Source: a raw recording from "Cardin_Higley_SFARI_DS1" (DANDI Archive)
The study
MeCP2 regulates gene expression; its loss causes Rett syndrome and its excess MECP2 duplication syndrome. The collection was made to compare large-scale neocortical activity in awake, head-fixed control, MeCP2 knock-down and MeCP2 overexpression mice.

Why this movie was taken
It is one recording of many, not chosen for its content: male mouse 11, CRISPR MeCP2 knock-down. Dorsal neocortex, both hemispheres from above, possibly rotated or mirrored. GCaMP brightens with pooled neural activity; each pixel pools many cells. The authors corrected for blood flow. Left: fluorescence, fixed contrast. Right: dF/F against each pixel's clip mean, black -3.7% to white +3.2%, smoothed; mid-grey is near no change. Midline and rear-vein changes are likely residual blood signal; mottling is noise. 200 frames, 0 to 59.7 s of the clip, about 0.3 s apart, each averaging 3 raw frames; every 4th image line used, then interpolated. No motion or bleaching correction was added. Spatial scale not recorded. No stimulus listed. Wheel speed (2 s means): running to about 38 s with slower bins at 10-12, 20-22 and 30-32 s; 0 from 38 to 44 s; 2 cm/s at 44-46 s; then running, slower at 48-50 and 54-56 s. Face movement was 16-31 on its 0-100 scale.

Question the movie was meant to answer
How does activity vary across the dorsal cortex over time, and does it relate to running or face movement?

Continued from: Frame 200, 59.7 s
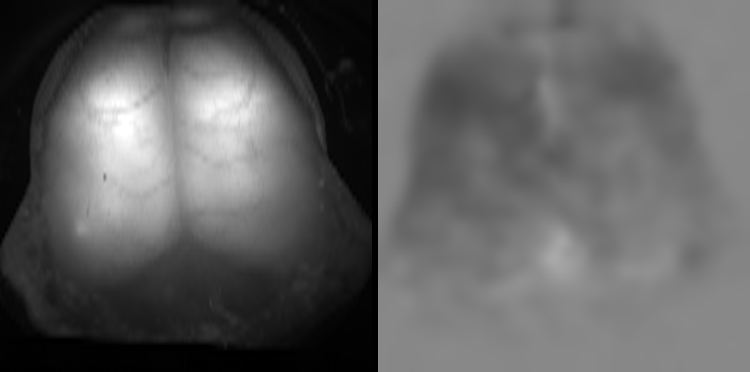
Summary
Limb somatosensory or adjoining motor cortex, identified only by position, varies most within a cortical sheet that also rises and falls together. Thalamic, callosal and arousal inputs could couple these areas; GCaMP reports their pooled activity, not which input acts. During running, the paired limb patches alternate between lulls of 1.5 s or less (0.0, 10.8-11.4, 21.6-22.8, 31.2-31.8, 54.9-55.5 and 57.3-57.6 s) and short activations (12.9-13.5, 18.3-19.2, 25.8-26.7, 45.9-46.2, 47.4-47.7, 50.1 and 53.7 s). Some lulls turn into strong rebounds within about a second, at 32.4-32.7 and 56.1 s. When the mouse stops, the patches fall by 37.8 s and stay about 2-3.6% below their mean until 45.0 s, while most other cortex is about 0.6-1.7% down. Probably limb feedback and motor drive are lost and arousal wanes; a partial recovery at 42.0 s without wheel movement shows that running is not the only influence. Broad activation returns at 45.6 s, and limb activation at 45.9-46.2 s. Swings in the midline and rear vein make many sheet-wide changes insecure, including those at 2.4, 20.1 and 56.7 s.

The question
The movie answers partly. Activity varies as shared rises and falls plus limb-centred events, often paired, lasting from under a second to several seconds. The clearest link to running is the sustained limb suppression around the stop (37.8-45.0 s) and the recovery at 45.3-47.7 s. This is one stop, but another recording of this mouse agrees: its limb patches lie about 0.6% below the rest of the sheet at rest, about 1% above it during running, and about 1% below it when the mouse slows to 2-4 cm/s. Within running the link is looser: four of six bins slower than 10 cm/s contain a limb lull, 14-16 and 48-50 s do not, and the lulls at 0.0 and 57.6 s need no slowing. Face movement is lowest (16-18) at the stop and in the 20-22 s bin (17). Across the 26 two-second bins outside the stop, limb activity rises with both wheel speed and face movement (rank correlations 0.57 and 0.45), which are themselves unrelated there. The midline follows speed as closely, and allowing for it removes the graded limb-speed relation (0.07) but not the face relation (0.48). Large midline veins change blood volume with locomotion in other mice [PMC11931294], so that gradient is not secure. Two-second averages cannot show which leads. One animal without a control cannot show a MeCP2 effect.

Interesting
1. Limb cortex swings from about -3% to about +3% between 31.8 and 32.7 s, and rebounds from below -3% to about +2% at 55.2-56.1 s, but not after 57.6 s. This could be release from inhibition or renewed limb input. The swings are fairly secure, their cause and exact size are not. Paw tracking with interneuron recording or silencing could separate these, and control mice would show whether knock-down matters.

2. The paired patches are often unequal, and the stronger side can switch within a second, between 18.3 and 19.2 s; after the 32.7 s peak one side shuts off about 0.3 s before the other. Loose callosal coupling or a change in limb use could explain it. Single strides probably cannot, because mice walk and trot at about 2.6-4.8 steps per second [PMC4763020] and each frame averages 0.3 s. I am fairly sure of the asymmetry and unsure of its cause. Full-rate imaging aligned to each paw, with callosal silencing, would test it.

3. Frontal-lateral cortex separates from limb cortex: it stays near its mean during limb activation at 18.3, 32.4, 53.7 and 56.1 s. It may follow whisking, licking or other face-related drive instead. Confidence is low, because movement can darken frontal edges and only 2 s face averages are available. Frame-matched face video and a calcium-insensitive fluorophore would help.

